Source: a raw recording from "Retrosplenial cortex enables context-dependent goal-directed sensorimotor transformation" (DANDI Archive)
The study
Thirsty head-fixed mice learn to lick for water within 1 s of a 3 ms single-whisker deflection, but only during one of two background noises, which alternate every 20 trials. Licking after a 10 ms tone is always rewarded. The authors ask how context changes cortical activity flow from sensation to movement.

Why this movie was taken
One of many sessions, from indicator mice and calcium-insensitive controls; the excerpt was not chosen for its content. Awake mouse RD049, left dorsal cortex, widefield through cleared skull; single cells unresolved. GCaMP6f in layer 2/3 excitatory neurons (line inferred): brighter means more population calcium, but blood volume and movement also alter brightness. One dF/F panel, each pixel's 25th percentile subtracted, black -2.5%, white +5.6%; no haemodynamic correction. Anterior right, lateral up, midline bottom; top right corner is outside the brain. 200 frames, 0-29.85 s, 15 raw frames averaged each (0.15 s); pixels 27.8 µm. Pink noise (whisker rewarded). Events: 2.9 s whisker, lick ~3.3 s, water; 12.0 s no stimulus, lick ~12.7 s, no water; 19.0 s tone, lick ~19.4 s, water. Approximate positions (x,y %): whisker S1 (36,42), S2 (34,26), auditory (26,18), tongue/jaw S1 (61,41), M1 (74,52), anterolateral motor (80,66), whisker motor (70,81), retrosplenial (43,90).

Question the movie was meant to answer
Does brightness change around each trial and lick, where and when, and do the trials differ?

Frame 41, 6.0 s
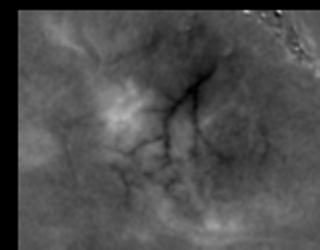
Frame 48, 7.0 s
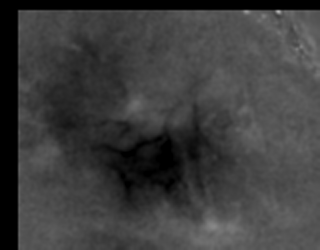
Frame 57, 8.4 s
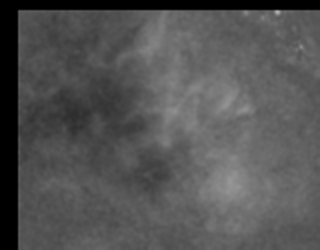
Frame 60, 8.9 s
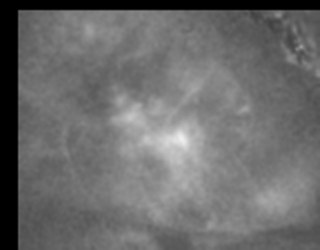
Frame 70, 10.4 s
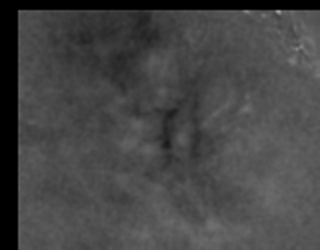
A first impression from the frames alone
Artery over orofacial cortex dilates about 1.5 s after each rewarded lick but not after the unrewarded one. Frames: the same tree darkens from about 4.9 s (lick ~3.3 s) and from about 20.9 s (lick ~19.4 s). After the unrewarded lick (~12.7 s) no dark tree follows, although whisker S1 was very bright then. Known: dilated arteries hold more light-absorbing haemoglobin. Earlier notes report similar dimming in a calcium-insensitive mouse, so blood is likely. Inference: drinking, arousal or sustained mouth movement drives it, and it could pass for an outcome-related cortical signal in uncorrected data. There are only two rewarded licks and one unrewarded lick.

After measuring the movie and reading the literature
Brain artery darkens after licking and movement bouts
In three calcium-indicator mice a surface artery over mouth cortex darkened 1.1-1.8 seconds after all six rewarded licks, probably because it held more blood, but a similar vessel pattern also followed one of three unrewarded licks and some moments with no reward, so these films cannot show that reward itself causes it.

The contrast this finding needs could not be tested: no clip has rewarded and unrewarded licks with equal bouts. The nearest test, a movement-only model, explained part of the effect and fell short after all nine rewarded licks.

The observation is real. In this clip a branching artery over mouth cortex darkens against its surroundings by 0.89 and 0.75 dF/F points after two rewarded licks, half-way at 1.8 and 1.6 s, and by 0.01 after the unrewarded one. A template from the first event recognises the second (r=0.73) and nothing between 13.2 and 17.5 s. A third, weaker tree at 10.35 s belongs to no trial.

Across three GCaMP mice the tree follows 6 of 6 rewarded licks. The GFP mouse dims after 3 of 3, with a poorly resolved tree and much motion. Shape, delay and dimming without a calcium sensor point to blood. Diameter was not measured.

The rewarded/unrewarded difference is weak. One of three unrewarded licks is followed by a dark vascular tree (RD039), only partly matching its rewarded pattern (r=0.45). Dips also follow movement bouts without recorded reward: -0.66 in RD049, -0.43 in RD039, -0.37 in this clip, and in the GFP mouse -0.24 and -0.21 beside rewarded -0.23 to -0.40. The two lick types also differ in movement: 1.05-3.15 s around rewarded licks, at most 0.30 s around unrewarded.

The artery trails image-based movement measures by 1.2-1.95 s in five movies, and the model predicts each left-out movie at r=0.57-0.86, above all circular shifts. Against this reading: rewarded residuals of -0.6 to -1.9 SD versus +0.06 to -0.63 for unrewarded licks; a strong short bout giving only -0.30; weak bouts giving no dip; an unrewarded dip after only 0.3 s of detected movement; failure of the edge-only model in the no-lick session; and event dips ranking as low as the 18th percentile here and 38th in the GFP mouse. The proxies share pixels with artefacts.

My reading is functional hyperaemia after licking, movement and cortical activation, about 70%, with a separate consumption, outcome or arousal part not excluded. Movement-driven pial dilation in awake mice is known (PMC8802326), and blood alters GFP brightness (PMC12119086). The source paper relies on GFP and tdTomato controls and, in passages read, does not discuss this late event. What remains new is a local example and a caution: post-lick comparisons later than about 1 s in such uncorrected recordings can contain blood signal.

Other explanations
1) Extra reward-, drinking- or swallowing-linked dilation. For: 6 of 6 rewarded versus 1 of 3 unrewarded GCaMP licks (Fisher one-sided about 0.08 by hand; licks within a mouse are not independent); 9 of 9 negative residuals. Against: RD039 unrewarded lick, non-rewarded bouts, and bout lengths of 1.05-3.15 s rewarded versus 0-0.30 s unrewarded. About 15% as a separate outcome or consumption term.
2) Arousal or autonomic dilation: inseparable without pupil or heart rate; about 10% as main driver.
3) Brain shift or defocus: edge flicker, bright ridges and relief-like vessels (GFP frames 100-106, 182) show it contributes; the smooth, delayed arterial trough with midline vessels still bright argues against it as sole cause. About 4%.
4) Neuronal suppression: may add to diffuse dimming; cannot alone make thin branches darker than tissue. About 1%.

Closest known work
Nearest: PMC8802326 (opened): review stating that facial and body movement, even brief whisking and twitches, dilates pial arteries in awake head-fixed mice. Same: movement-linked pial response over seconds. Different: measured diameters; no rewarded/unrewarded lick contrast in passages read. Left as new: only an example over orofacial cortex after licks in uncorrected widefield GCaMP.
PMC12119086 (opened): GFP brightness tracks vessel cross-section in behaving mice; licking moves the brain. Different: two-photon, locomotion and visual tasks.
PMC8285666 (opened): similar lab task; negative intrinsic signals about 1 s after a visual stimulus and positive ones at midline/front in tdTomato mice. Different: no post-reward arterial tree in passages read.
PMC7332290 (opened): widefield GCaMP; unrewarded licking lacks sustained licking. Same confound; not vascular.
PMC6493772 (opened): reward size alters task-related blood responses in monkey V1. Different species and area.
PMC7481125, PMC7556878: not opened, titles and openings only.

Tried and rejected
Registered main mask applied to RD049's second session, to avoid circularity: dips to -0.54 and -0.50 (absolute index) at +1.6 s. Global brightness as predictor: weaker (r -0.32 to -0.64, lags 1.5-3.75 s). Retrograde spread: not supported; the trunk leads. GFP vessel mask is fragmentary, so it is not a clean vessel-level control. No claim is made from a reward test: only 3 unrewarded licks, all with short bouts.
Could processing create it? Averaging 15 frames and 0.8 px smoothing blur by 0.15 s and about a pixel; the 25th-percentile offset is constant per pixel; neither makes delayed trees. Dim vessel pixels may exaggerate dF/F contrast, clipping hides part of event 2, and uncorrected motion adds ridges. The excerpts are single 30 s clips from sessions, so frequencies are not estimates.

